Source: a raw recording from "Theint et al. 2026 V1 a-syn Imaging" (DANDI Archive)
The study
The authors inject primary visual cortex (V1) of Thy1-jRGECO1a mice with alpha-synuclein pre-formed fibrils, which seed aggregates, or a control solution, then image awake mice through a cranial window over the following months. They ask how cortical alpha-synuclein pathology affects spontaneous and visually evoked activity.

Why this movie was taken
It is one of many sessions, not chosen for its content and possibly uneventful. The mouse is awake and head-fixed, 7 months after injection; fibrils or control is not stated. Two-photon imaging, upper layers of V1, 100 µm deep. Left: jRGECO1a fluorescence (calcium indicator, brighter when neurons and processes fire; it does not report aggregates). Right: same field, dF/F above each pixel's 30th percentile, black 0% to white +60%; faint flickering grain is photon noise. By protocol, gratings in one of 8 directions are shown to the opposite eye for 1 s, with 3 s gray between; onsets and directions are unknown. The clip covers 0 to 59.6 s in 150 frames, each averaging 4 raw frames (0.4 s), smoothed and rigidly aligned; motion in depth remains. Pixels 1.1 µm.

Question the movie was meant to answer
What activity, if any, do neurons and processes in this field show during grating presentation, where and when?

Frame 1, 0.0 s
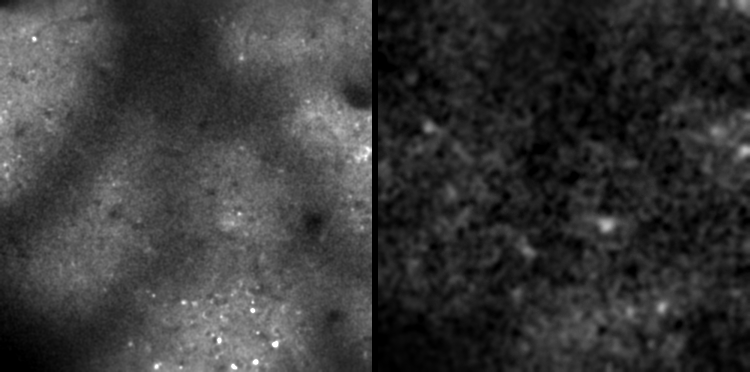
Upper-layer V1 is mostly resting here, with calcium clearly raised in only a few small sites. At 100 µm, around the layer 1/2 border, the tissue is largely neuropil: dendrites, many probably apical tufts of deeper pyramidal cells, interwoven with axons, which explains the diffuse jRGECO1a glow with few distinct somata. The broad dark bands are probably shadows of overlying pial vessels, so activity beneath them is poorly sampled.

In V1 generally, thalamic and cortical inputs drive neurons tuned to grating direction. Spikes and strong dendritic depolarization open calcium channels, and jRGECO1a brightens. In Thy1-jRGECO1a lines the signal halves within about 0.11 to 0.18 s after a response [PMC6181368], so it can be almost gone one frame later. Locomotion and arousal also change this activity. The experiment asks whether fibril-seeded pathology alters it, but this animal's treatment is unknown.

At this moment, dF/F is clearly raised in a compact spot near the center, over a brighter patch that could be a small soma or dendrite, and in sites at the right margin. A weaker spot on the left seems to trail into a thin oblique line, perhaps a dendrite segment. Most of the intense baseline puncta in the lower neuropil show little matching dF/F, so they are probably lysosomal jRGECO1a, which accumulates in these lines [PMC6181368] and responds weakly, rather than firing cells. One frame cannot tie any of this to a grating.

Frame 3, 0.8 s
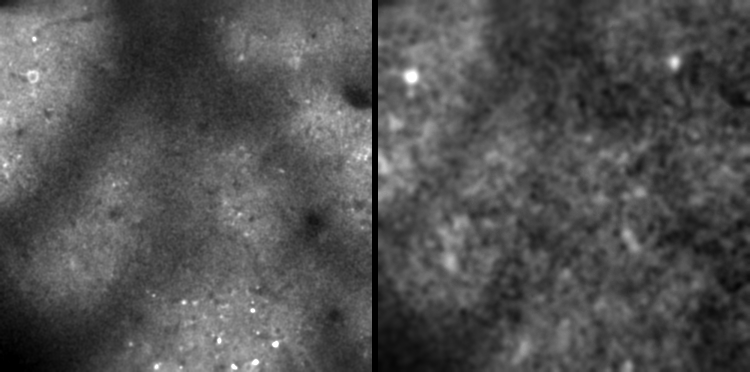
By 0.8 s a neuron in the upper-left neuropil has probably fired, most likely a burst of spikes. Its soma, not distinguishable at 0.4 s, now stands out as a ring about 13 µm across, with a dF/F peak some 40 percentage points above its surroundings. The indicator fills the cytoplasm and is largely kept out of the nucleus, which leaves the dark center. A second compact site lights up at upper right and could be another soma or a dendrite cut in cross-section.

Calcium also rises diffusely, by about 20% over the whole field and most in the left-hand neuropil, as expected if many dendrites and axons receive shared input. In other V1 recordings, neuropil responds to moving gratings more reliably than single cells do [PMC5519560]. A grating or an arousal change could cause this, but neither can be identified here. The earlier left spot is gone by 0.4 s and the central one has weakened, so those events were brief.

Fixed bright puncta keep nearly the same brightness above their surroundings while the neuropil around them rises, so a focus shift or brighter illumination is unlikely to explain the diffuse change.

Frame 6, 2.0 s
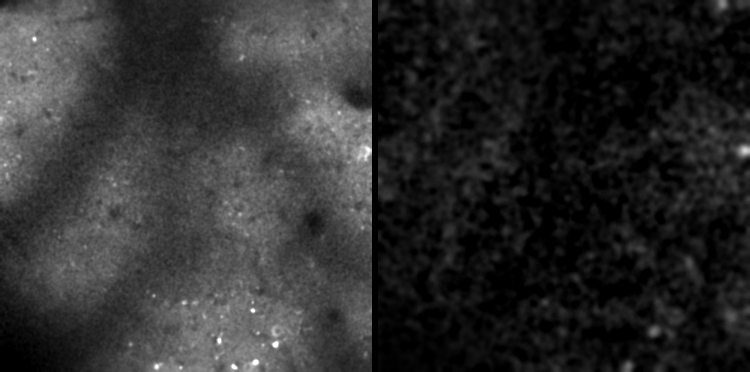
The shared neuropil activation ends here and the field returns close to resting calcium, with the center and right dimming before the left. The upper-left neuron stays strongly raised through 1.2 s, weakens by 1.6 s and is gone by 2.0 s, as expected if its burst stopped and calcium was pumped out and buffered while jRGECO1a unbound. The upper-right site fades sooner, to about half by 1.2 s, so it probably fired less or stopped earlier.

As the population quiets, other sites peak. A compact site at the bottom edge is strongest at 1.6 s. A cell at the right margin, already raised at the start, brightens again, modestly at 1.6 s and strongly at 2.0 s, with a ring-like outline suggesting a soma. A fainter ring also appears among the lower puncta at 2.0 s, with a dark nuclear center and a modest dF/F rise, so it is probably another soma firing. Their separate timing argues against one common drive to all cells.

The decline could be the end of a grating response or of an arousal-linked episode. Its pace, from about 15% to 3% in 0.8 s, is compatible with calcium clearance alone.

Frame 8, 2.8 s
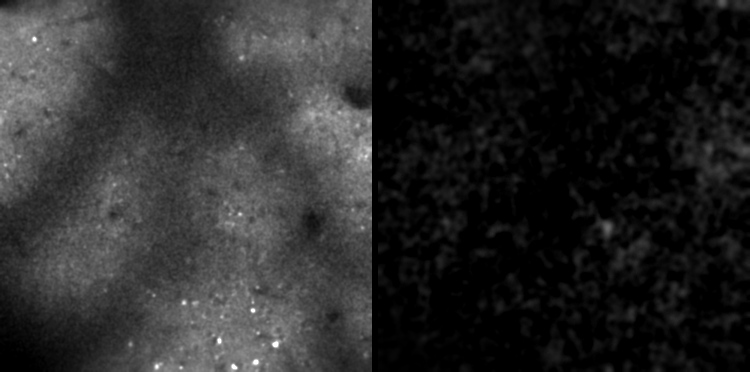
V1 stays near rest across this interval, with activity confined to a few brief local events. The right-margin cell is still raised but weaker at 2.4 s, and has sunk into a faintly raised local neuropil by 2.8 s. This stepwise fall suggests a short spike burst that ended near 2.0 s, leaving calcium to be cleared as the indicator unbound. The faint haze around it probably reflects weak activity in nearby dendrites and axons.

At 2.8 s a compact site near the center brightens modestly, beside a cluster of baseline puncta and within a few micrometers of the spot that was raised at 0.0 s. The same small structure may be active again. It is only a few micrometers wide, so a dendrite segment or bouton cluster is more likely than a soma. With one frame, it remains tentative.

The ring among the lower puncta is no longer raised by 2.4 s. In this mouse line jRGECO1a signals halve within 0.2 s [PMC6181368], so one frame is enough for a short burst to clear, and the neighboring fixed puncta have not dimmed with it. No field-wide response suggests a grating onset.

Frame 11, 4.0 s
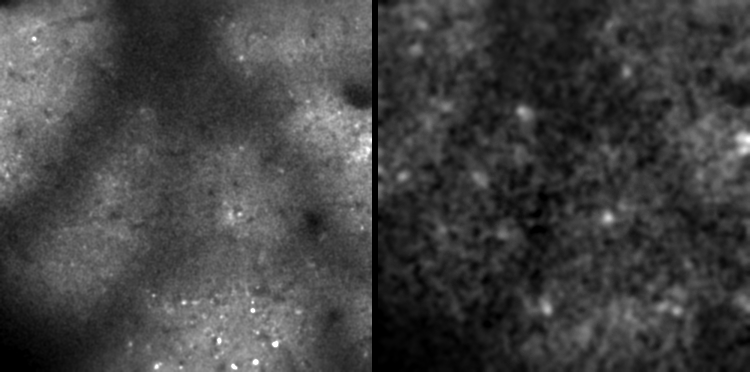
Calcium in the upper-layer neuropil climbs again, in steps from 3.2 to 4.0 s, until faint dF/F covers most of the field outside the darkest shadows, about 13% above baseline. Many dendrites and axons are probably receiving shared input. A grating could drive this, as could locomotion or arousal, and one more rise since the 0.8 s episode is too little to establish a stimulus rhythm.

The right-margin cell that was active around 2.0 s leads, firing again with a sharp jump at 3.2 s while the rest of the field is still quiet. It weakens by 4.0 s, when a second site about 12 µm away becomes the brighter one. Activity there has passed from one structure to its neighbor rather than staying in one cell. Elsewhere, small sites mostly change from frame to frame, including a central spot and one beside the upper vessel shadow at 4.0 s, which suggests brief dendritic or axonal events.

Fixed puncta keep almost the same brightness above their surroundings through this rise, so calcium, not a change of focal plane, is the main cause of the diffuse signal. A small focus change could still add to individual spots.

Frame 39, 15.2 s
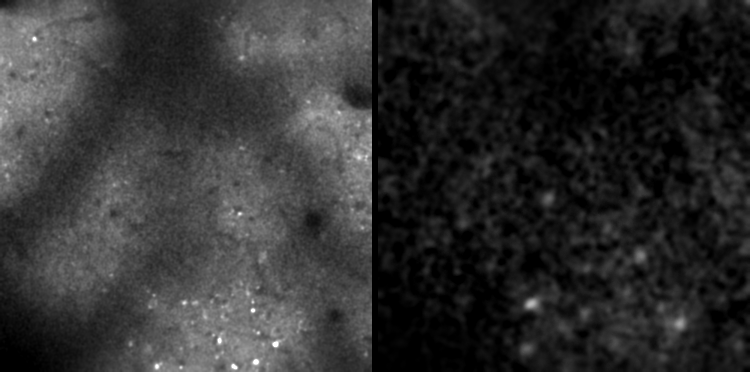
V1 has gone through three strong shared rises since 4.0 s, and the field is back near rest by 15.2 s. Neuropil calcium peaks at 4.8, 8.8 and 12.8 s, exactly 4 s apart and in step with the 0.8 s episode, as expected if each grating drives many dendrites and axons. Between peaks the field falls as low as 5% below baseline. A weaker broad rise near 6.8 s does not fit the rhythm. The upper-left ring-shaped neuron joins the first peak, at 5.2 s, and not clearly the other two.

Single cells also act outside the peaks. The right-margin cell is raised again from 6.0 to 7.2 s. Near the center, a dome-shaped profile about 15 µm across with a darker interior, probably a soma, becomes the brightest site of the interval at 10.4 to 11.2 s and fades by 12.0 s, with weaker spots strung obliquely beside it that could be its dendrite. It fires before the 12.8 s peak, so shared drive does not explain it.

A site beside a small dark profile outlasts that peak until 13.6 s, while another at the edge of the lower puncta persists from 14.4 to 15.6 s, suggesting separately timed local activity. Onsets remain unknown, but a repeat at the grating period makes arousal alone a poor explanation.

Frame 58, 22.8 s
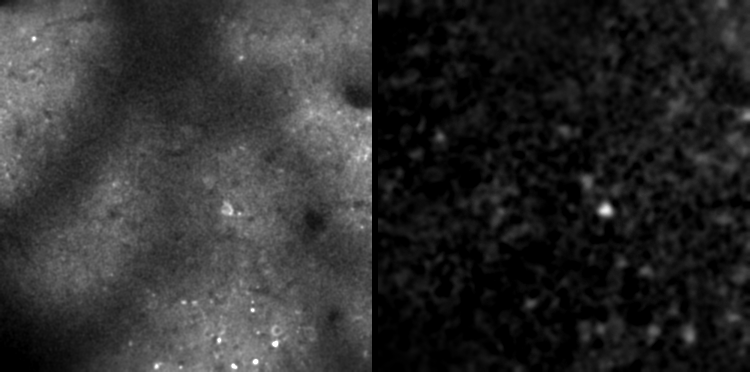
V1 keeps its rhythm through this interval, and at 22.8 s a separate cell near the center is active. Shared neuropil rises peak at 16.8 s, modestly, and at 20.8 s, strongly at about 19%, again 4 s apart and in step with the earlier peaks. A smaller broad rise at 18.8 s falls between them and does not fit. The field drops to 10% below baseline at 20.0 s and to 14% below at 22.0 s. Fixed puncta do not dim in proportion, so this is probably a real fall in calcium signal after each activation rather than dimmer illumination or lost focus. The rises are proportional to local brightness, in vessel shadows too, which favors tissue fluorescence over stray stimulus light.

The upper-left ring-shaped neuron rises with the neuropil, peaks at 21.2 to 21.6 s and is still fading at 22.4 s, consistent with a spike burst. Away from the peaks, a compact site at the edge of the lower puncta flashes strongly at 18.8 s.

The central cell that was active around 10.8 s now shows its soma outline and high dF/F again, in a field only just recovered to baseline, so its firing does not follow the shared rise. Faint rings also appear among the lower puncta, probably other somata beginning to fire.

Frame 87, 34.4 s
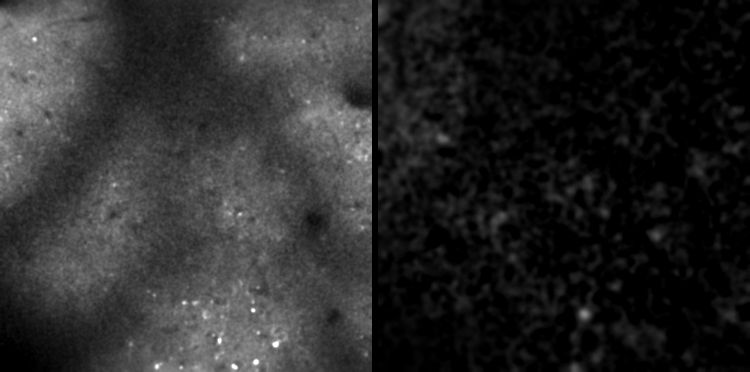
V1 passes through several more shared activations and is back near rest by 34.4 s, with different neurons active during and between them. Neuropil calcium rises at 24.8, around 29 and at 32.8 s, about 10% each and strongest on the left, continuing the 4 s rhythm. Similar rises at 23.2 and 27.6 s fall between those times, so not all shared activity follows that cycle. The field dips to about 10% below baseline at 26.0 and 30.0 s.

The upper-left ring-shaped neuron takes part in two of the three rhythmic rises. It is raised at 29.2 to 29.6 s, and strongly at 33.6 s, when a thin process, probably its dendrite, is lit where it leaves the soma, and a second, fainter soma shows close by. Its near-loss by 34.0 s fits jRGECO1a's decay in this mouse line.

The central cell keeps a different schedule. It stays high to about 24.0 s with a compact neighbor joining at 23.2 to 23.6 s, then is raised again at 26.8 to 28.0 s and at 30.4 to 31.2 s, mostly while the field around it is quiet. A ring-shaped soma among the lower puncta also fires at 23.2 and 28.0 s. Such firing looks independent of the shared drive, or tied to another part of the cycle.

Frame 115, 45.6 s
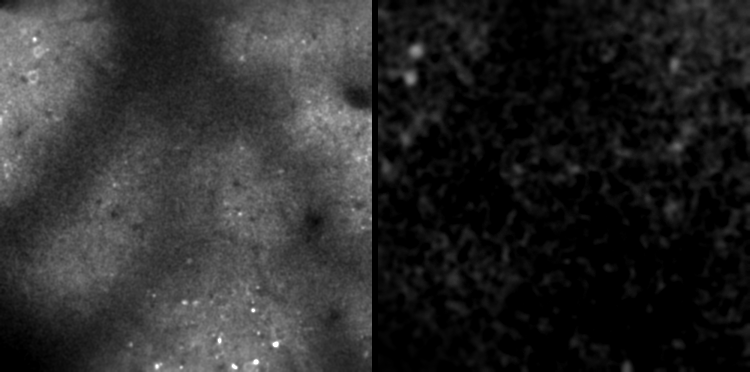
V1 runs through three more shared activations on the 4 s rhythm, and at 45.6 s two neighboring upper-left neurons still hold raised calcium as the neuropil settles. The peaks come at 36.8 s, strong at about 17%, at 40.8 s, weak at 6%, and at 44.8 s, about 13%. The field falls well below baseline between them, to about 19% below at 42.4 s. Fixed puncta keep their brightness far better than the neuropil through that trough, so it is probably a real calcium decline.

The most striking cell here is a new one in the left neuropil, beside a small dark profile. It lights up with the 36.8 s rise, reaches some 65 percentage points above its surroundings by 37.6 s and stays raised beyond 38.4 s, long after the neuropil has cleared, so it probably fired a prolonged burst. Just before, at 35.6 s, a compact left-hand site and a ring-shaped soma among the lower puncta fire in a nearly quiet field.

The lower upper-left ring, the recurrent neuron, does not clearly join at 36.8 s but fires late in the 40.8 s rise, at 41.2 to 41.6 s, and again from 45.2 s. The second ring stands out only at 45.6 s, suggesting a later burst. Before the 44.8 s peak, calcium returns first at the right, by 43.2 s, and then spreads.

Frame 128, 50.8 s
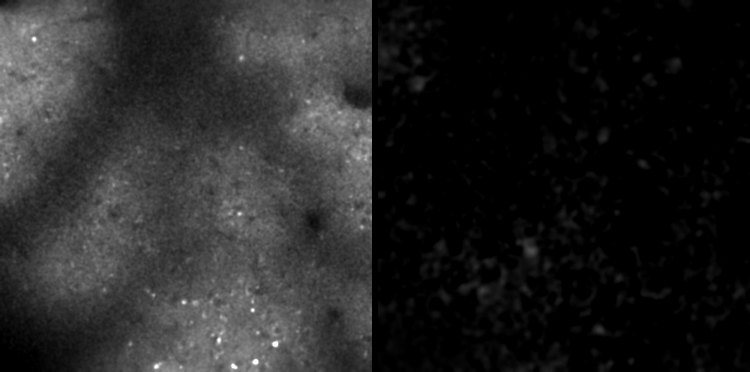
V1 passes through another shared activation, again 4 s after the last. At 46.4 s the whole field lies about 15% below baseline except for a ring-shaped neuron beside the two upper-left cells, about 12 µm from the recurrent one. Landmarks around it have not moved, so this is probably a third cell firing separately.

Calcium then rises faintly on the right at 47.2 s, is ahead on the right and in the lower neuropil by 48.0 to 48.4 s, and is broad, including the left, at its 48.8 s peak. By 49.2 s the lower right has already dimmed. This right-first order, as at 43.2 s, could mean inputs arriving in sequence. At 48.8 to 49.2 s the recurrent upper-left neuron and the upper-right site are both active again, supporting common input.

The neuropil signal vanishes at 50.0 s and sinks to 17% below baseline at 50.4 s, yet faint signal returns at both sites by 50.8 s. The fixed puncta do not dim with it, so a real post-activation drop in calcium is likelier than a change of focus or illumination. A small lower-central site also brightens modestly at 50.8 s. The timing again fits the grating cycle, and an arousal change would not by itself keep that period.

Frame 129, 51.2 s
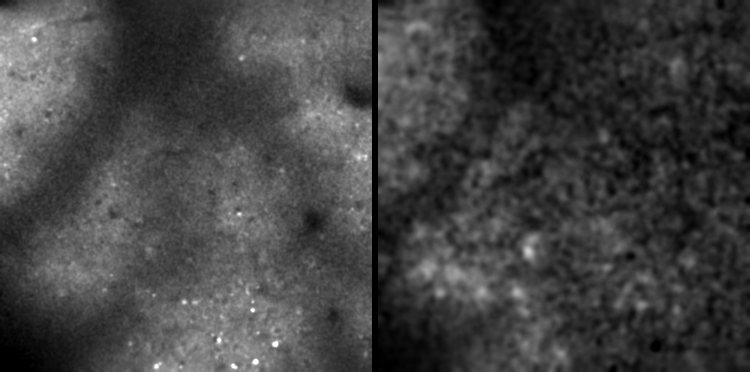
V1 neuropil brightens again across most of the field, recovering in two 0.4 s steps from 17% below baseline at 50.4 s to about 13% above it now, most strongly in the left and lower-left tissue. Shared input to many dendrites and axons could produce this. It comes only 2.4 s after the 48.8 s peak, however, when the 4 s rhythm of earlier peaks would put the next one near 52.8 s. A rebound from the preceding trough, an arousal change or spontaneous activity therefore fits better than a regular grating response.

This rise is also left-weighted, unlike the right-first rises before it, so a different set of inputs may be active. Fixed puncta keep their brightness above the surrounding tissue, so a focus shift is not needed to explain the step.

The lower-central site is good evidence of local activity, because it was raised at 50.8 s and is now brighter in the same place, consistent with a small soma or dendrite firing. Several spots along the lower-left neuropil are newly raised, and a second compact site has come up just below the lower-central one. The recurrent upper-left neuron no longer stands out, so it has not clearly joined this rise.

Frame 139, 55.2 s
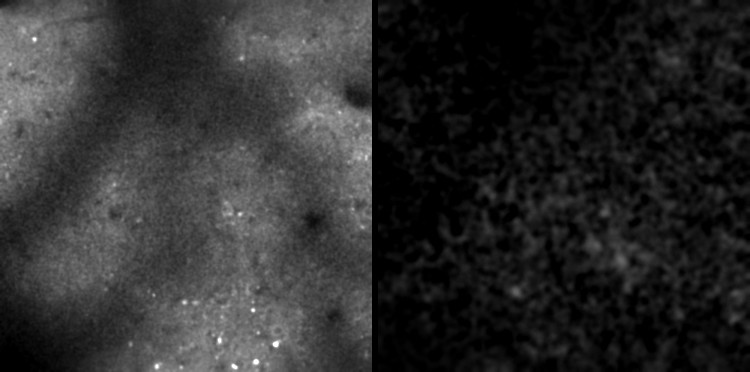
V1 runs through two episodes here and returns to rest, with faint calcium again at 55.2 s. The off-rhythm activation of 51.2 s peaks at 51.6 s and has mostly subsided by 52.0 s, taking the lower-central site with it. A neighboring compact site just below it is strongest at 51.6 to 52.0 s and stays raised through 52.4 s, as expected if a small dendrite or bouton cluster kept firing.

At 52.8 to 53.2 s many small sites brighten together across the central, left and upper-right tissue, while the lower right stays near baseline. This rise is weaker, about 8%, but it arrives where the 4 s rhythm predicts, 4 s after the 48.8 s peak, so it is the better candidate for a grating response. The upper-right site and the cell at the left shadow edge take part. Some fixed puncta look slightly dimmer in these frames, so a small focus change may add to single spots.

At 54.0 s the field is just below baseline, except for an arc at the central patch, probably the central cell active several times before. By 55.2 s faint calcium returns at the right and lower center, with the left less raised. This is before the next peak would be due, so it may be the slow approach seen before other peaks.

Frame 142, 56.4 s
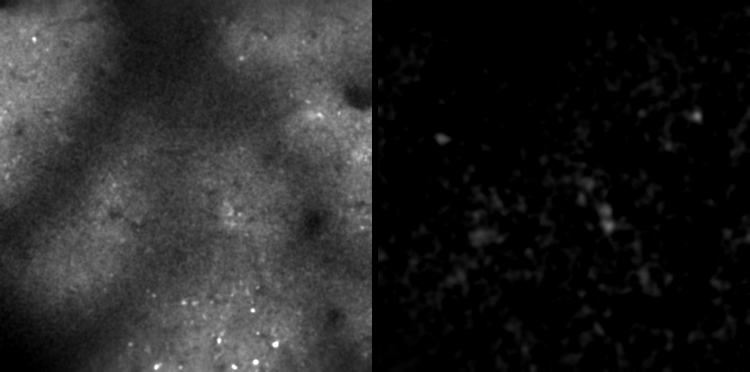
V1 neuropil stays weakly active and then returns to rest, without a shared activation yet. Calcium remains low and mostly on the right and center through 56.0 s, never fills the left, and is about 3% below baseline by 56.4 s. On the 4 s rhythm the next peak is not due until about 56.8 s, so this weak signal falls between expected responses and neither supports nor contradicts grating drive.

Small sites outlast the neuropil. The central cell rises from 55.6 to 56.0 s and persists at 56.4 s, when a second spot appears just below it, consistent with parts of one small cell or dendrite firing, or with two neighbors. Like several of its earlier events, this one comes late in the cycle, while the surrounding neuropil is quiet. A site on the bright upper-right patch, beside the round dark profile, turns on at 56.0 s and is nearly as strong at 56.4 s. A compact upper-left spot appears only at 56.4 s, at a place that has flashed before.

The field changes by only a few percent here, so the local events stand out more clearly than the modest final drop.

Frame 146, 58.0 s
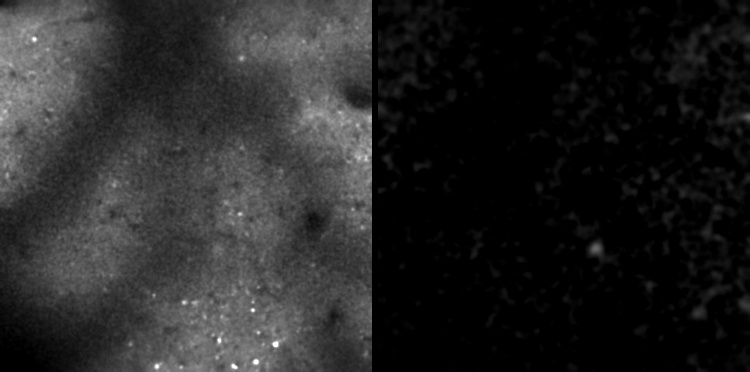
V1 neuropil goes through a shared activation here, and the upper-left ring-shaped neuron, the recurrent one, fires with it. Calcium rises diffusely over the center and right at 56.8 s, then includes the left at 57.2 s, when that neuron's soma is strongly raised. The peak is modest, about 6%, and follows the 52.8 to 53.2 s rise by about 4 s and the 44.8 s peak by about 12 s, so it continues the grating period. Arousal could set its size but would not by itself keep that timing.

The field falls to about 5% below baseline within 0.4 s at 57.6 s. In Thy1-jRGECO1a lines the indicator signal halves in under 0.2 s [PMC6181368], so calcium clearance could account for the loss of the rise in one frame. The slight undershoot resembles those after earlier activations. The upper-left neuron still holds a weaker signal then, and has lost it by 58.0 s.

The central and upper-right spots from 56.4 s were lost by 56.8 s, so they were brief. At 58.0 s a new compact lower-central site brightens in nearly resting tissue, possibly a small soma or dendrite firing; one frame leaves this tentative. A right-margin site is also raised.

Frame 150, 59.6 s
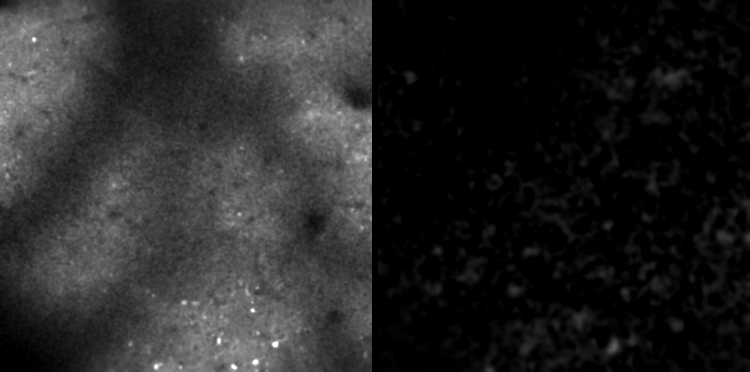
V1 stays mostly near rest as the clip ends, while two small sites hold raised calcium through a field-wide dip. The lower-central site from 58.0 s is lost by 58.4 s, so that event was brief. At 58.4 s weak dF/F spreads through the right and lower neuropil, with little on the left. The lower-right site turns on with a faint oblique line beside it, perhaps a dendrite, and the right-margin site is at its strongest. At 58.8 s the field falls to about 11% below baseline, but both sites remain. The lower-right one is stronger at 59.2 s and both fade by 59.6 s. Their persistence suggests real local calcium events, not carried by the surrounding neuropil.

The dip itself is probably also a real fall in neuropil calcium, because fixed puncta keep their brightness through it.

Faint, patchy calcium returns on the right at 59.2 s and reaches the lower tissue by 59.6 s. Neither this nor the 58.4 s rise falls where the 4 s rhythm would put a peak, the last being near 57.2 s and the next due after the clip ends. They are therefore better read as activity between gratings than as new responses, although unknown onsets leave this unproven.

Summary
Upper-layer V1 neuropil mixes dendrites, many probably apical tufts of deeper cells, with axons. When shared input drives them, calcium enters through opened channels and jRGECO1a brightens, then fades within a few tenths of a second. Here the tissue was activated about every 4 s for the whole minute, with peaks near 0.8, 4.8, 8.8, 12.8, 16.8, 20.8, 24.8, 29, 32.8, 36.8, 40.8, 44.8, 48.8, 53 and 57.2 s. Several were followed by falls of 10 to 20% below baseline.

The upper-left ring-shaped neuron fired with 9 of these 15 peaks, near 0.8, 5.2, 21.2, 29.2, 33.6, 41.2, 45.2, 49.2 and 57.2 s. Other cells kept their own timing: a central soma at 10.4 to 12, 22.8 to 24, 27, 30.8, 36 and 56 s, right-margin sites throughout, and a left cell that burst from 36.8 s. Shared drive and independent local activity therefore coexist.

The fast collapses are within the indicator's reach, since its signal halves in 0.11 to 0.18 s in Thy1-jRGECO1a lines [PMC6181368]. Fixed puncta stayed constant on average to about 1% while the neuropil around them swung from about 15% below to 10% above its median, so focus or illumination changes are not the main cause. The field ended about 8% dimmer than it began, probably through slow drift or bleaching, or less activity.

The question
Largely answered for when and where, not for tuning. The whole-field signal follows a 4 s cycle, the grating period. The cycle explains 47% of its variance, far more than periods of 2.8 to 5.2 s, and each cycle has a local peak 0.8 to 1.2 s after multiples of 4 s. Three of four other grating sessions checked show the same period, while one black-screen session does not, so grating-locked activity is very likely. It is spread through the neuropil of the whole field and joined by the upper-left neuron and an upper-right site.

Rises near 6.8, 18.8, 23.2, 27.6, 51.2 and 58.4 s fall outside that phase and may be rebound, late responses, arousal or spontaneous activity. A stimulus-locked startle or eye movement could also contribute to the rhythm. Stray screen light is unlikely to dominate, because the change scales with tissue brightness. Without logged onsets and directions, tuning cannot be established, and unknown treatment prevents any conclusion about pathology.

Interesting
1. The upper-left neuron joins some rhythmic activations and skips others, including 8.8, 12.8 and 16.8 s, while the neuropil responds each time. This is what direction tuning would look like when 8 directions alternate, though chance failures or brain state could do the same. I am confident of the recurrence and the timing, not the cause. Stimulus logs, running and pupil records would separate these.

2. Activity at the right margin changes hands. A lower site flashes repeatedly until about 21 s and then is nearly silent, while a neighboring site, seen earlier near 10 to 12 s, is prominent from about 23 to 59 s. The quiet structure stays visible afterward, so a switch in active cells is likelier than depth drift. Imaging several depths with an activity-independent label would test it.

3. The neuropil often drops below its resting level after a shared activation, while fixed puncta do not. This could be suppression of ongoing activity after each grating. Simultaneous electrical recording would test it.

4. Most intense puncta in the lower neuropil persist for the whole minute with little dF/F. They are probably lysosomal jRGECO1a, which is bright and poorly responsive [PMC4846379], though some could be lipofuscin. Lysosomal and phospho-synuclein staining could identify them.

